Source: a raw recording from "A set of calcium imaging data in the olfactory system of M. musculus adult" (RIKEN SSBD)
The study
The authors use in vivo two-photon calcium imaging at successive levels of the adult mouse olfactory system, comparing activity during nasal airflow and during odors at several dilutions.

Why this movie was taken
It is one of many odor trials, not chosen for what it shows. A tracheotomized mouse expresses the calcium sensor GCaMP3 in mitral/tufted cells of the olfactory bulb; that these are dendrites in glomeruli is inferred. The odor is "Hex" (hexanoic acid or hexanal), 1:100, read from the file label. Exposure lasts 12 s; onset near 55 s is inferred from sampled trials, not recorded, so offset would be near 67 s. Artificial sniffing is inferred at one cycle per 0.6 s, with no airflow trace. Both panels show the same 306 x 24 µm strip, 0.66 µm per displayed pixel. Top: fluorescence, lightly smoothed. Bottom: dF/F against the 48-53 s mean, blurred by 4 µm: black no change, red +30%, yellow +80%, white +150% or more, blue -25%, cyan -50%. Frames are 0.097 s apart, each a mean of 3 scans, from 48.0 to 75.9 s of an 81 s recording. Motion and bleaching are uncorrected; detector offset is not subtracted.

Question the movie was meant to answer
Does fluorescence in this strip change around the odor period or with the sniff cycle, and if so where and when?

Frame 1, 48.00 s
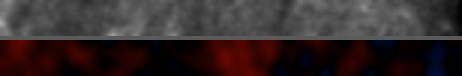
The strip probably crosses several glomeruli, where mitral and tufted cells spread their apical dendritic tufts among olfactory sensory axons. Known wiring gives each glomerulus input from neurons expressing one odorant receptor type. Those axons release glutamate onto the tufts, while periglomerular and short-axon cells restrain both release and dendritic excitation. Calcium enters the depolarized dendrites through voltage-gated channels and NMDA receptors, and GCaMP3 reports it with a lag of a few hundred milliseconds. Because sensory neurons also respond to air pressure, and the tracheotomy separates nasal airflow from breathing, sniffing alone can drive this circuit before the odor adds receptor-specific input.

At this moment, about 7 s before the inferred odor onset, the dendrites are at rest or under airflow drive only. Mottled neuropil is interrupted by dim gaps, and one domain about 90 µm across is glomerulus-sized, though its identity is not proven. GCaMP3 is modestly above its baseline mean in a mid-strip patch roughly 45 µm wide beside that domain, and more weakly at the far end of the strip. The patch could be sniff-locked or spontaneous calcium, but one frame cannot exclude noise or tissue motion. The small dip near the dim opposite edge is weak evidence for inhibition, since little baseline signal exists there.

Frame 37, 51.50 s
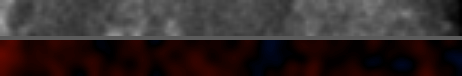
The dendrites carry a small calcium rhythm at the inferred sniff rate before any odor, so airflow alone probably drives this circuit. At the bright end, GCaMP3 swings by about 8% above and below its mean every 0.6 s, cresting near 48.5, 49.1, 49.7, 50.3, 50.9 and 51.5 s. The glomerulus-sized domain and the neuropil between the bright end and the mid-strip zone follow at about 2-3%, and the domain's inner border at nearly 4%. The mid-strip patch swings at 2-3% too, with crests about 0.1 s later, so its apparent comings and goings are mostly this cycle.

The rhythm spans broad territories of neuropil, is absent from the dim opposite edge, and comes with sideways tissue movement of only about 0.1 µm, so a lamp flicker or lateral shift is unlikely; a small focus movement with each air pulse is not excluded. In tracheotomized rats, pumped deodorized air likewise imposes a rhythm on the bulb, probably through pressure-sensitive sensory neurons [PMC3027679]. The bright end, set apart by a dim gap, is driven most strongly and may belong to a separate glomerulus. No lasting rise or inhibition appears.

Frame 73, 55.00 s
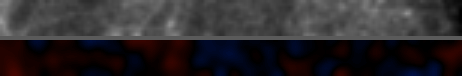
A small process probably takes up calcium briefly before the inferred odor onset, while the airflow rhythm continues around it and no glomerulus-sized domain is recruited. From about 53.5 s an oblique structure about 13 µm long, between the bright end and the mid-strip zone, rises in GCaMP3 to a peak of roughly 20% at 53.8-54.1 s. It falls to about 10% by 54.2 s and is only slightly raised at 55.00 s. A rise with decay over about a second suits a spontaneous burst in one dendritic branch, since shared sensory input should excite many tufts in a glomerulus together. The structure was already visible and looks more elongated at its peak, so tissue shift into focus remains possible.

The bright end keeps swinging by about 8% around its mean with each inferred sniff, and both large territories by 2-3%. The mid-strip zone follows the same cycle but sits slightly lower on average, about 3% below its mean from 53.8 s, as does the glomerulus-sized domain near 54 s. Focus drift or bleaching could explain so small a shift, and the timing argues against odor-driven suppression unless onset came earlier than inferred.

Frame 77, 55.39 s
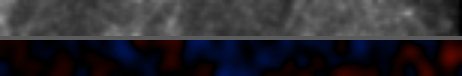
The dendrites show no clear odor response in the first 0.4 s after the inferred onset. This is weak evidence against a response, since odor delivery, receptor transduction and GCaMP3's own lag could each delay a visible rise.

The airflow rhythm runs on through this interval. GCaMP3 crests at 55.10 s, about 8% above its mean at the bright end and about 2% in both the glomerulus-sized domain and the neuropil beyond the mid-strip zone, then returns to or just below the mean by 55.29 s. The crest comes about 0.6 s after the previous one, so it is another sniff-timed swing, not an odd movement. The dendrites are therefore near the low point of the cycle at 55.3-55.4 s, and odor-laden air may not yet have reached the receptors.

The oblique process stays faintly raised and the mid-strip zone about 2-3% low, both as before onset. A small spot near the dim edge reaches about 10% at 55.39 s, within the range of its earlier flickers, so it is not evidence of a response.

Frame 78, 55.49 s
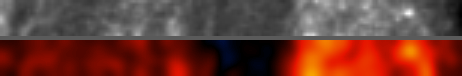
The dendrites in the glomerulus-sized domain take up calcium abruptly and together, the first event in this movie that looks like an odor response. Within one frame, about 0.5 s after the inferred onset, GCaMP3 goes from near baseline to roughly 25-60% above it across about 90 µm. Such a synchronous rise suits many tufts sharing a burst of sensory glutamate, and it begins where the airflow rhythm was about to turn upward. Odor therefore probably reached the receptors with this sniff; dendrite-to-dendrite excitation may help synchronize the tufts.

The rise stops sharply at the domain's inner border, and the adjoining mid-strip zone stays near its mean over about 50 µm. That contrast, with bright structures staying in place, argues against simple tissue movement and supports the domain being one glomerulus. Beyond the zone, neuropil rises only to about 15%, most at the oblique process, which could be weaker input or a small focus shift. The dim edge, where a small spot flickered earlier, rises only to about 12%, so that spot was probably not a forerunner.

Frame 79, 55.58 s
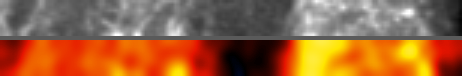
The odor-like response now recruits a second territory: dendrites on the other side of the quiet mid-strip zone take up calcium together. Over about 125 µm, GCaMP3 climbs in one frame from roughly 10-20% to 35-50% above baseline, and the oblique process and a few neighboring spots approach 80%. This spread is too broad and its structures too steady for the focus shift I allowed earlier, so the weak rise at 55.49 s was probably the start of this response. The extent could be one large glomerulus or two adjoining ones.

The first domain keeps rising, to about 60-90%, strongest along its inner border. Its lead of about a frame could reflect stronger or earlier sensory input; both territories may have started together, with the weaker one rising more slowly.

The zone between them stays near its mean over about 40 µm. It is probably interglomerular tissue or unresponsive dendrites, and active inhibition is not needed to explain it.

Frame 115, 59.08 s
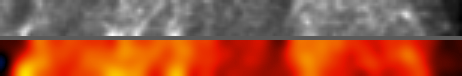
The dendrites in both territories are driven anew with each inferred sniff, while the response passes its peak. GCaMP3 in the first domain crests at about 85% on average, and near 100% along its inner border, at both 55.8 and 56.3 s, with a dip to 55% between. The second territory needs another sniff or two to reach its largest crests, about 90% at 56.4 and 56.9 s. Each later cycle rises and falls by 20-35 points, as expected if every sniff brings a new burst of sensory glutamate. Averaged over a cycle, the first domain declines to about 44% by 59 s and the second to about 59%. Adaptation of the sensory neurons explains similar declines in other work [PMC4585128]; synaptic depression or presynaptic inhibition could add to it.

The mid-strip zone was not unresponsive: it climbs more slowly to a cycle average near 28% by 57 s, with crests about 0.2 s after the first domain's. That lag argues against scattered light and fits weaker, later dendritic input.

The bright end rises to 35-40% by 57 s, then returns almost to baseline by 59 s and loses most of its rhythm. Its drive is therefore transient, or local inhibition soon overtakes it.

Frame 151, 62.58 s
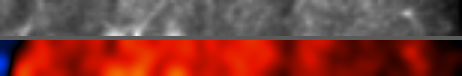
The odor-driven calcium response fades while odor is presumably still arriving, though each inferred sniff still renews it. Averaged over a cycle, GCaMP3 in the first domain declines from about 44% to just under 30%, its inner border staying highest near 40%; the second territory declines from near 60% to about 35-40%. Both still swing by 20-30 points every 0.6 s, so the dendrites have not stopped following the sniffs; the average drive has weakened. Adaptation of sensory neurons is the simplest account, with local inhibition a possible addition.

The mid-strip zone holds a cycle average near 25% as its neighbors fall, with crests to 45% at 61.2 s and 38% at 62.5 s. At 62.6 s it exceeds most of the first domain mainly because its crest comes later, when the domain is already at its low point. Scattered light from the domain cannot explain a delayed crest, so this is probably neuropil with its own slower drive.

The bright end sinks to about 5-10% below its pre-odor mean, and more than 20% at its edge. Its sniff rhythm, about 8% either way before odor, stays near 2%. Losing the airflow-driven swing along with the mean favors suppression of these dendrites over simple drift.

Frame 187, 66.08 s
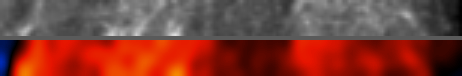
The dendrites hold a reduced calcium plateau late in the inferred odor period, and that plateau is a train of sniff-timed swings. GCaMP3 in the first domain moves between about 13% and 30-36% in every 0.6 s cycle, with an average near 25% that barely changes. The second territory swings from about 20-25% to 36-48%, after an early crest of 54% at 63.0 s, around an average of 31-33% from 64 s. Continued sensory drive with each sniff, balanced by adaptation and inhibition, could maintain such a steady level. No lasting recovery occurs in the first domain; its apparent rise from 62.6 s is the next part of the cycle.

The mid-strip zone keeps the same rhythm, its crests still about 0.1-0.2 s late, while its average falls from about 20% to 10%. Its brief returns, as at 64.2 s, are those crests, so spontaneous bursts or tracheal breathing need not be invoked. Its weak drive appears to adapt further than its neighbors' over these seconds.

The bright end levels off near 10% below its pre-odor mean with its rhythm still much reduced, as if these dendrites remained suppressed for as long as odor lasts.

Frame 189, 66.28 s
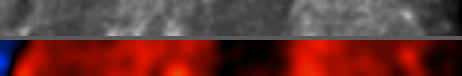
The dendrites pass through the trough between two sniff-driven bursts, still before the inferred odor offset near 67 s. GCaMP3 in the second territory falls from about 33% to 20% above baseline in 0.2 s. A pause in sensory glutamate between sniffs, with calcium clearing, explains this: falls of the same size and speed have come in every 0.6 s cycle since the response began.

The first domain runs slightly ahead, as before. It reaches its low point, about 14%, at 66.18 s and is already climbing at 66.28 s, most along its inner border, when the second territory is only reaching bottom. The mid-strip zone is still falling, from about 11% to 2%, because its cycle lags both. A focus shift or brightness change should move all three together, so this order favors staggered drive to separate sets of dendrites. With the next rise already under way in the first domain, nothing here suggests that odor has ended.

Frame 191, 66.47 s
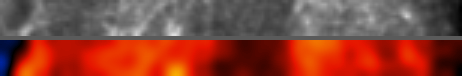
The dendrites in both territories regain calcium within 0.2 s as the next sniff-timed burst arrives. The first domain leads: by 66.37 s, GCaMP3 has climbed from about 20% to 30% above baseline, and to 40-50% along its inner border. The second territory rises more gradually, from about 20% to 35% by 66.47 s, and one process near its inner side exceeds 60%. The mid-strip zone barely changes at first and then rises to about 10%.

The first domain also led by about a frame at odor onset and has done so through most of the cycles since. That steady order fits a fresh sniff delivering sensory glutamate, with one territory driven earlier or harder. The mid-strip zone's late rise is the same cycle arriving with a longer delay, and a focus shift is not needed to explain it. No airflow trace exists to fix the sniff phase, but the regular 0.6 s spacing over many cycles makes sniff locking likely.

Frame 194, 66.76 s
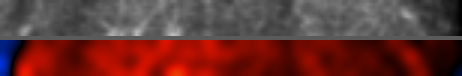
The dendrites in both territories lose calcium signal again as the sniff-driven burst ends, the first domain first. GCaMP3 there is already falling by 66.57 s, from about 31% on average to 11% by 66.76 s, with its inner border near 15%. The second territory peaks at about 37% at 66.57 s, then drops to about 20%. The mid-strip zone crests last, at about 19% at 66.57-66.66 s, while the first domain is falling.

The three zones thus pass through one cycle in sequence, and the first domain's two low points lie 0.6 s apart, as in earlier cycles. Glutamate bursts with each sniff, followed by calcium clearance, fit well. The mid-strip zone's apparently opposite movement is its delay of about a third of a cycle, so inhibition by the first domain is not required, though inhibition could contribute to the delay. The bright end also dips with the cycle, from about 3% to 10% below its pre-odor mean. The first domain's trough is only slightly lower than the last, which says nothing about odor ending.

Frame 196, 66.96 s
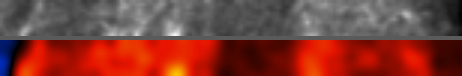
The dendrites in both territories rebound, as a fresh sniff-driven burst of sensory glutamate would predict. GCaMP3 rises first along the first domain's inner border, to about 22% above baseline at 66.86 s, while the second territory has not changed. By 66.96 s that border reaches about 32%, locally above 40%, and the domain as a whole about 25%. The second territory climbs from 20% to about 30%, and the process near its inner side to nearly 70%.

This rise comes about 0.6 s after the last one, keeping the spacing of the earlier cycles. The mid-strip zone reaches its own low point, about 10%, during this rise because its cycle runs late, so its fall beside rising neighbors is a delay in drive and gives no direct evidence of lateral inhibition or movement.

The rebound shows that sensory drive has not yet ended just before the inferred offset, although residual odor could also sustain it. Airflow alone is a poor explanation, since before odor it moved these territories by only 2-3% either way.

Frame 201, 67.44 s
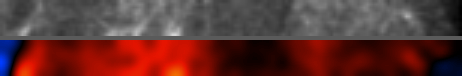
The dendrites in both territories complete another rise and fall, straddling the inferred odor offset. GCaMP3 in the first domain crests near 28% on average at 67.05-67.15 s, with its inner border near 36%. The second territory crests at 67.15 s at about 50%, with its strongest process above 80%, well above its last crest of 37%. Strong sensory drive therefore probably still reached it around 67 s.

GCaMP3 then falls in both: by 67.44 s the second territory is near 23% and the first domain near 11%. The first domain again turns down most steeply, and its signal flattens at 67.44 s, close to when the next trough is due. A burst of glutamate with each sniff fits this cycle as it did the earlier ones. The second territory's fall to less than half in 0.3 s also shows that calcium clearance and GCaMP3 decay here are fast enough to follow a 0.6 s cycle.

The mid-strip zone follows weakly, cresting near 14% at 67.15 s and falling to about 4%. This trough alone cannot show that odor has ended.

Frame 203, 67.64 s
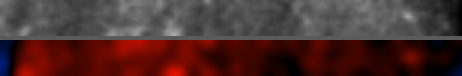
The dendrites in the first domain fail to make the rebound that a fresh odor-laden sniff should have produced, the first good sign that odor drive is ending. After its last two troughs, this domain regained much of its signal within 0.1-0.2 s. This time GCaMP3 only holds near 10-12% above baseline at 67.54 s, then slips to about 6% by 67.64 s. The second territory keeps falling, from about 23% to 14%, with its strongest process dropping from nearly 50% to about 30%.

The first clear response came about 0.5 s after inferred onset, so a similar delivery delay would put the last odor-driven input near 67.5 s. The brief hold could be a weak airflow or residual-odor response, or noise. Meanwhile the bright end turns upward on schedule, from about 10% to 4% below its pre-odor mean, so nasal airflow has probably not stopped; it is the odor-driven part that is missing. One missed rebound is not conclusive.

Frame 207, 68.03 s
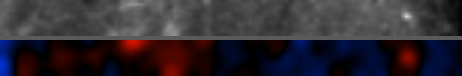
The odor-driven calcium response is collapsing in both territories, as expected once sensory axons stop releasing odor-evoked glutamate. The first domain falls from about 4% above baseline at 67.73 s to 1-2% below it by 67.93-68.03 s, and to about 5% below along its inner border. It has now gone about 0.9 s since its last crest without another, so the missed rebound was probably a real loss of odor-linked drive. The second territory declines more gradually, from about 11% to 4%, with a patch and a process toward its inner side holding longest. That slower course fits calcium clearance and GCaMP3 decay after stronger activity.

The first domain's undershoot could reflect post-odor inhibition or weaker airflow drive, but bleaching or drift since the baseline period is possible: the mid-strip zone also sinks to baseline. The bright end swings from about 4% to 11% below its pre-odor mean, continuing its reduced cycle from a still suppressed level. The outer process of the first domain stays near 15% and looks sharper, which may be focus rather than persistent calcium.

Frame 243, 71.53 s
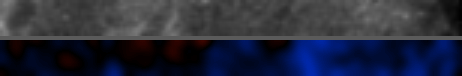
The dendrites return to an airflow-driven state, but the first domain responds to the sniffs far less than before odor. By 68.6 s GCaMP3 there is about 7% below its pre-odor level, then 8-10% below, with its inner border near -12%. Its sniff rhythm has shrunk from about 2.5-3% to about 0.6% either way. The second territory is back at its pre-odor mean and still swings by about 2%, so neither uniform bleaching nor a halt in airflow can explain the difference.

The undershoot is deepest where the odor response was strongest. Loss of the mean together with the rhythm fits adapted sensory axons that respond less to airflow; lingering presynaptic inhibition could have the same effect. In other work, mitral/tufted responses fall after long odor exposure because the sensory neurons adapt [PMC4585128]. The mid-strip zone also sinks by about 5% with a weaker rhythm, so it may share this change, or slight drift may add to it.

The bright end recovers from its odor-period dip between 68 and 70 s, and its rhythm of about 8% returns in full. That quick release once odor drive stops supports suppression of these dendrites during odor.

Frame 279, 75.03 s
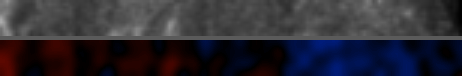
The dendrites keep following airflow after the odor, and the first domain only partly regains its pre-odor state. GCaMP3 in the domain eases from about 8-9% below baseline to about 6%, and from about 12% to 8% along its inner border, while its sniff rhythm grows slightly, from about 0.5% to 1% either way, still well below the 2.5-3% seen before odor. The second territory stays at its pre-odor mean with its usual swings of about 2%, and no territory shows a domain-wide calcium rise.

The deficit is still present about 8 s after inferred offset, too long for GCaMP3 clearance and probably for a dendritic afterhyperpolarization. The mean and the rhythm recover together, which fits slow recovery of adapted sensory axons that were giving weaker airflow drive. Drift or bleaching might lower the mean, but would not readily reduce the rhythm to a third in this domain alone.

The bright end, where GCaMP3 had dipped during odor, again swings by about 8% either way around a mean 2-5% above baseline. Its level of about 10% at 75.0 s is a crest of that cycle, not a steady offset.

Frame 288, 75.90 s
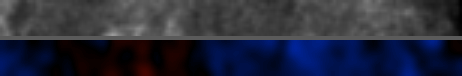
The dendrites end the movie under airflow drive alone, with no odor-like calcium rise in either territory. The first domain remains 6-8% below its pre-odor level and about 10% below at its inner border, with only a faint rhythm. The second territory swings between about 3% above and 2-3% below baseline, and the bright end from about 10% above to 5% below and back again, each once every 0.6 s.

These swings match the size and spacing of those before odor, so they are probably the same airflow response, fully restored in the bright end and the second territory. The mid-strip zone moves with them, at about 2% and from a slightly lower mean. The bright end's fall within 0.2 s is ordinary for its cycle. Since it recurs with so little sideways tissue movement, calcium driven by each air pulse is the better explanation, though a focus movement with each pulse cannot be ruled out without an airflow trace.

The first domain's remaining deficit in both mean and rhythm, beside neighbors that have recovered, still points to weakened sensory drive there. Bleaching or drift may account for part of the lower mean.

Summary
Sensory axons carrying odor and airflow signals release glutamate onto mitral and tufted dendrites in glomeruli; the depolarized dendrites admit calcium, which GCaMP3 reports, while local interneurons restrain the drive. From 48 to 55.4 s the dendrites followed a small 0.6 s rhythm, about 8% either way at the bright end and 2-3% elsewhere, probably airflow drive. At 55.49 s, dendrites in a domain about 90 µm wide, probably one glomerulus, took up calcium together. By 55.58 s a second territory, about 125 µm wide, had clearly joined; the zone between them rose later and more weakly. GCaMP3 crested at 55.8-56.9 s, then declined to a plateau lasting to about 67 s, as sensory adaptation or inhibition could explain. Throughout, both territories rose and fell by about 20-35 points every 0.6 s. The bright end rose to 35-40%, then sank below its pre-odor mean and lost most of its rhythm until odor ended. Both territories lost most of their response by 68.03 s. The airflow rhythm then returned in the bright end and continued in the second territory, while the first domain stayed low and weakly modulated through 75.9 s.

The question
The movie answers both parts. Both territories rise at 55.49-55.58 s, peak by 56.9 s and stay raised until about 67 s, matching the inferred odor period. Sharp borders and steady structures argue against movement as the main cause. Three other trials with the same odor behave alike, but without a blank trial odor specificity is not established.

Fluctuation at 0.6 s per cycle is present before, during and after odor. It is strongest at the bright end without odor and in the two territories during odor. The cycle is staggered in space: the second territory follows the first domain by slightly less than a frame, and the mid-strip zone by 0.1-0.2 s. In all four trials the odor response starts at the same phase of this rhythm, about 0.25 s before the expected airflow crest. Sideways movement at this rate is only about 0.1 µm. In tracheotomized rats, pumped air imposes such a rhythm and stopping it abolishes the rhythm [PMC3027679]. Without an airflow trace, sniff locking is strongly supported but not proven, and small focus movements could contribute.

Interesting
First, the bright end is excited briefly and then suppressed, losing its airflow rhythm while its neighbors stay active, and recovering within about 2 s of offset. The same sequence occurs in all four trials. Lateral or local inhibition could cause it, as could sensory input that saturates or fades. I am fairly sure of the event, less of the cause, because the strip catches only a few micrometers of this structure. Imaging the whole glomerulus, with sensory-axon calcium alongside, would test it.

Second, after odor the first domain sits 6-10% below its pre-odor level and its airflow rhythm falls from about 2.5-3% to 0.6%, recovering to only about 1%, whereas the second territory keeps most of its rhythm. All four trials show this. Adapted sensory axons fit best, as in earlier work on habituation [PMC4585128]. Airflow-only trials at several delays after odor, with sensory-axon imaging, would test it.

Third, the first domain leads at onset and in most later cycles, while the mid-strip zone lags. I am confident of the order, which repeats in four trials, but not its cause: earlier sensory input, stronger input or local inhibition could each set it. Faster line scans across dilutions, with airflow recorded, would separate latency from strength.

